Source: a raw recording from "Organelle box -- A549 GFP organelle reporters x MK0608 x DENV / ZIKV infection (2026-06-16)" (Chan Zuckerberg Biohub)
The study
Live human A549 lung adenocarcinoma cells, each well carrying one GFP organelle marker and one mCherry virus reporter, were filmed with or without dengue or Zika virus, and with MK-0608 (a chemical inhibitor of viral genome replication) or its solvent DMSO.

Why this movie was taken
It is one field of well D3 (16 fields, which may overlap): dengue virus plus 30 uM MK-0608. Wells with the same marker are uninfected with DMSO (A3), uninfected with drug (B3) and dengue with DMSO (C3). Nobody chose it for what it shows. Top left: GFP-G3BP1, a stress granule marker, maximum projection that may not span the whole cell depth. Top right: label-free phase, one plane. Bottom left: mCherry pAL40, the dengue sensor. Bottom right: merge, GFP green, mCherry magenta. From general knowledge, not the record: such sensors are anchored in the endoplasmic reticulum and move into the nucleus once cut by the viral protease. Spinning-disk confocal; 0.353 µm per pixel. Four frames, at 0, 6, 12 and 18 h; filming began a few hours after virus was added, dose not given. Gamma 0.7, fixed contrast; bright parts can saturate. No bleaching, drift or focus correction. Cells can move, divide or detach unseen between frames.

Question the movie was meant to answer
In dengue-exposed cells given MK-0608, do the distributions of the sensor and of G3BP1 change over 18 h, and in which cells?

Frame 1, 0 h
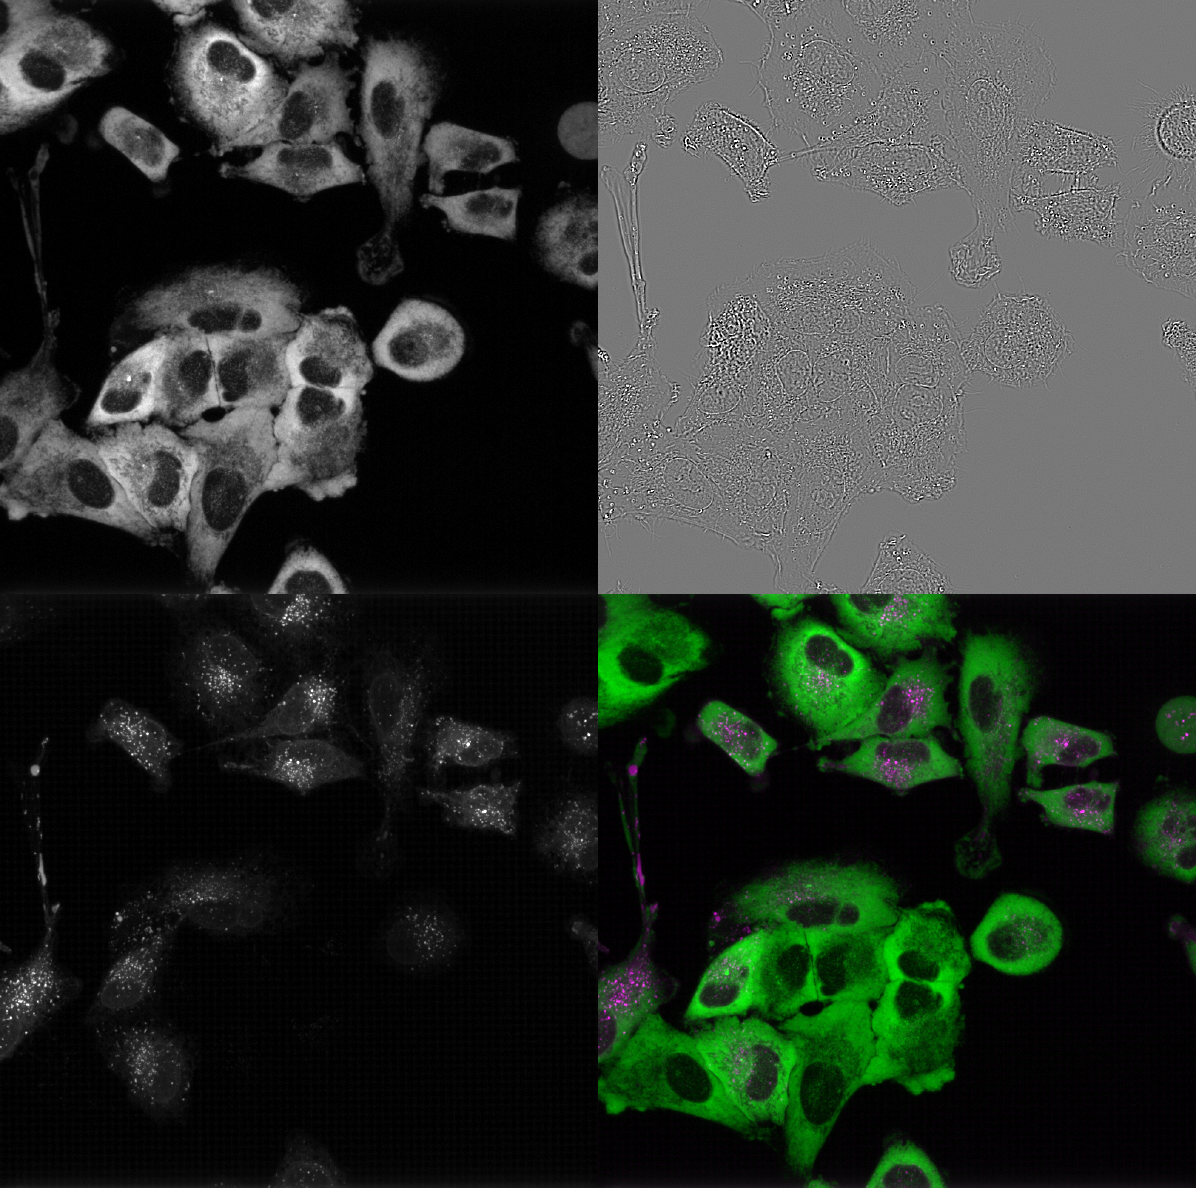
These A549 lung epithelial cells carry two readouts of dengue infection. G3BP1 is a cytosolic RNA-binding protein. When stress stalls translation, it condenses with untranslated mRNA into stress granules, which flaviviruses are known to suppress in other work (PMC8857493). The pAL40 sensor is probably tethered to the ER, where dengue translates its polyprotein; cleavage by the viral protease should release mCherry to the nucleus. MK-0608 blocks genome copying but not entry or translation of incoming RNA, so the test is whether too little protease accumulates to convert the sensor.

At this start, a few hours after virus was added, the cells look unstressed by this marker: G3BP1 is spread through the cytoplasm and largely excluded from nuclei, with only a few isolated bright dots, notably beside the nucleus of one cell in the large cluster, too few to call a granule response. One rounded cell at the field's edge has G3BP1 throughout its body, probably because it is in mitosis with its nuclear envelope open. The sensor sits mostly in perinuclear puncta over a faint cytoplasmic haze, with thin rims around several nuclei, as expected of intact sensor in the ER and the nuclear envelope continuous with it; no nucleus is clearly filled. Some nuclei show a weak haze, possibly from cytoplasm above or below. The puncta occur in uninfected cells too, so they are not a product of infection; they may be lysosomes or aggregates, since mCherry resists acid quenching (PMC3931630). Sensor levels differ widely, and several clustered cells show almost none, so those cells cannot report infection either way.

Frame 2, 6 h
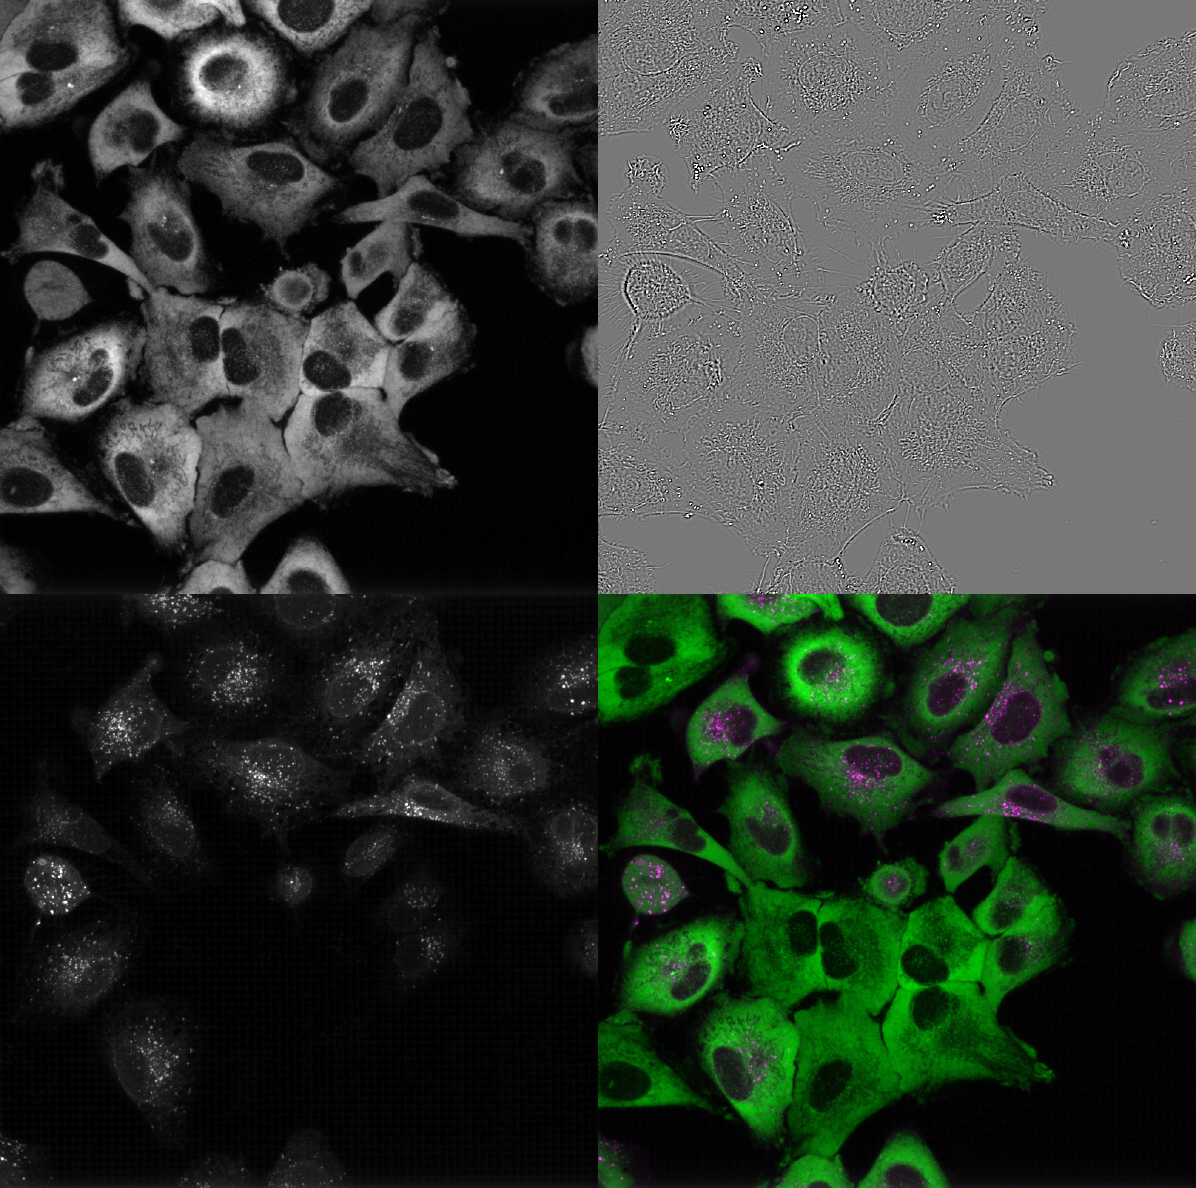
The cells stay motile and well spread without a clear protease or stress response. In sensor-bearing cells, pAL40 remains in perinuclear puncta, a faint ER-like haze and thin nuclear rims, as at 0 h, which fits intact sensor in the ER and the nuclear envelope. Their nuclei show only a weak haze, of the kind uninfected cells also have, and none is evenly filled, so this is not convincing cleavage. A field of the dengue well without drug already has about ten filled nuclei at this time, so the hour is not too early for cleavage as such. The dark nuclei here therefore fit MK-0608 holding protease down, though cells that were never infected would look the same.

G3BP1 is still diffuse and nucleus-excluded, with a few isolated dots, as at the start. The low-sensor core of the cluster persists and stays uninformative.

One left-hand cell is now round, with retraction fibres, large sensor puncta and G3BP1 across its whole body except a dark central bar. The bar is probably a metaphase plate, so this cell is most likely dividing rather than dying. It may be the bright-sensor cell that had a long process there before. More cells occupy the upper field, through migration, division or both.

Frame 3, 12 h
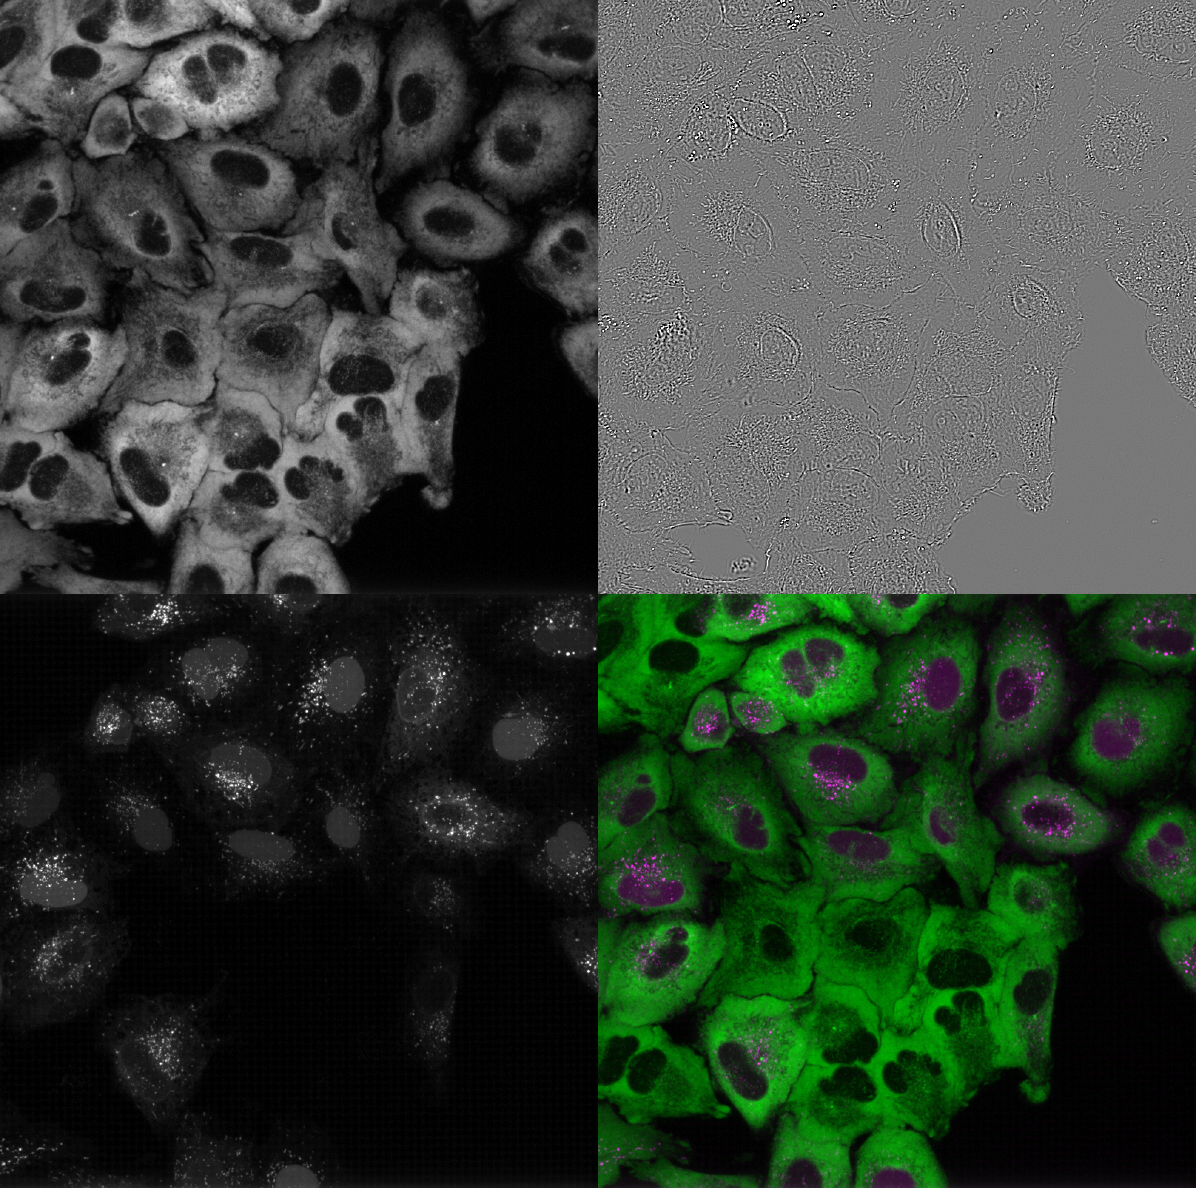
Many sensor-bearing cells have now released mCherry from the ER. In about a dozen, mostly in the upper field and along its edges, pAL40 fills the nucleus evenly and outshines the cytoplasmic haze, which it did not at 6 h. The likeliest cause is dengue protease cleaving the tether: the uninfected fields viewed, with or without MK-0608, show puncta and nuclear rims but no such filling, so neither the drug nor routine host cleavage explains it. The protease may come from incoming RNA or from replication that escapes the drug. Release here still lags infection without drug, where the field viewed already had filled nuclei at 6 h and has them in nearly every sensor-bearing cell now, so MK-0608 probably delays protease build-up rather than preventing it. Perinuclear puncta persist, and several sensor-bearing neighbours still have dark nuclei, so conversion is uneven.

G3BP1 stays diffuse and nucleus-excluded, including in converted cells, so sensor release comes without visible stress granules.

Division probably continues: two small, rounded, sensor-positive cells look like sisters, and the lower cluster holds more, smaller cells. Several of these have lobed nuclei, which is not a sign of division or infection, since uninfected A549 cells here have them too. The cluster's low-sensor cells still cannot report.

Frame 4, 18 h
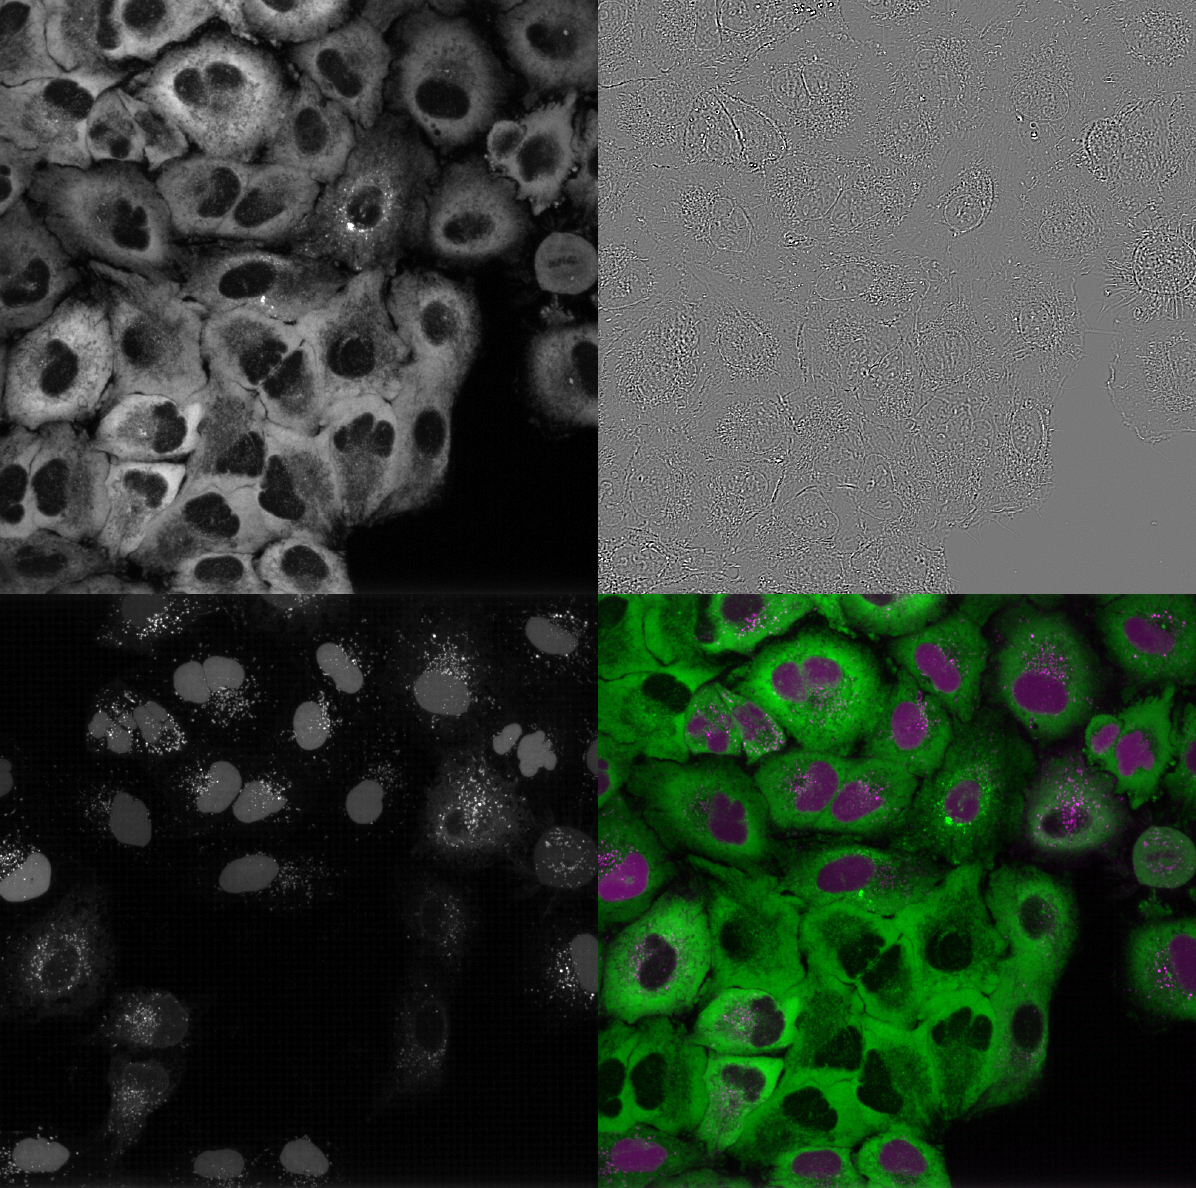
Sensor release has advanced, and two of the converted cells now condense G3BP1. In most sensor-bearing cells of the upper field, pAL40 fills nuclei more brightly than at 12 h, by about 1.8-fold in typical intensity, while the cytoplasmic haze fades, as expected if protease keeps cutting the ER-bound pool. About twenty cells are converted, and the two small sister-like cells now have filled nuclei too. About six sensor-bearing cells keep unfilled nuclei, some with a clear rim, so their sensor is still largely intact. Uninfected cells given the same drug show no filling at this time, so dengue protease is the likely cutter. In the field viewed without drug almost every sensor-bearing cell is converted, so 30 µM MK-0608 probably slowed protease accumulation here but did not prevent it.

Two adjacent cells, already converted at 12 h, have bright perinuclear G3BP1 foci, probably stress granules, though aggregates are possible. Similar foci appear in some converted cells of the undrugged dengue field but not in the uninfected fields viewed, which ties them to infection. Most converted cells keep G3BP1 diffuse, so granules are rare and not an obligatory result of conversion.

Division continues: one rounded cell shows a metaphase-like plate excluding G3BP1, and its open nucleus makes sensor location uninformative. The cluster's low-sensor core still cannot report.

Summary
Dengue-exposed A549 cells report viral protease through pAL40: uncut sensor should stay on the ER, and cut mCherry should enter the nucleus. G3BP1 reports stress through condensation into granules. At 0 and 6 h, the sensor sits in perinuclear puncta, faint haze and thin nuclear rims, as in uninfected cells, so most of it probably remains tethered. G3BP1 is diffuse and nucleus-excluded, except in rounded, probably mitotic cells. By 12 h, about a dozen cells have mCherry-filled nuclei, so release becomes evident between 6 and 12 h. By 18 h, about twenty cells are converted, with typical nuclear intensity about 1.8 times that at 12 h, while cytoplasmic haze fades, as expected if cutting continues. Dengue protease is the likeliest cause, made from incoming RNA or from replication escaping MK-0608, because uninfected fields with and without the drug show no such filling. Two adjacent converted cells form G3BP1 foci only at 18 h, so release occurs without visible granules in most cells. The population also becomes denser and keeps dividing, with metaphase-like cells at 6 and 18 h.

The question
Largely answered for this field. The sensor changes from perinuclear and cytoplasmic (0 and 6 h) to nuclear in many sensor-bearing cells (12 and 18 h), mainly in the upper field and along the edges. About six sensor-bearing cells still have unfilled nuclei at 18 h, and the cluster's low-sensor cells cannot report. G3BP1 stays diffuse except in two converted neighbours with bright foci at 18 h. The controls viewed place this between extremes: uninfected fields (one with DMSO, two with drug) show no filling at any time, while a dengue field without drug has about ten filled nuclei at 6 h and nearly all sensor-bearing cells converted by 12 h. A second field of the drugged dengue well also converts mainly between 6 and 18 h, with many cells still unfilled. Thus 30 µM MK-0608 probably delayed and reduced sensor release without abolishing it. This rests on one well per condition and one undrugged dengue field; more fields, replicate wells and a viral RNA measurement are needed to size the delay and to tell incoming RNA from escaped replication.

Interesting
Sister-like pairs share sensor state at 18 h: at least two pairs in the upper field have filled nuclei, while a lower pair, perhaps daughters of the unconverted cell there at 12 h, both keep only faint nuclear haze. One upper pair lies where a single converted cell was at 12 h, so daughters may simply inherit released mCherry, or infection itself. Confidence is low because divisions were unseen; frequent imaging with lineage tracking would test it.

Perinuclear puncta persist in converted cells while haze fades, and uninfected cells have them too. They may be lysosomal mCherry or aggregates that protease cannot reach, so puncta should not count as uncut ER sensor. Persistence is clear, identity uncertain; lysosome staining and a cleavage-resistant sensor would test it.

G3BP1 foci may follow sensor release with a lag. Several converted cells of the undrugged dengue field have bright foci by 12 h, about six hours after its first filled nuclei; here the only two appear at 18 h, in cells converted by 12 h; the uninfected fields have none. Flaviviruses usually suppress stress granules (PMC8857493), so these may be cells where suppression fails. Confidence is low with two cells here; imaging past 18 h with a second granule marker would test it. The lobed nuclei common at 12 and 18 h are not evidence for drug or virus, since uninfected cells show them from the start.

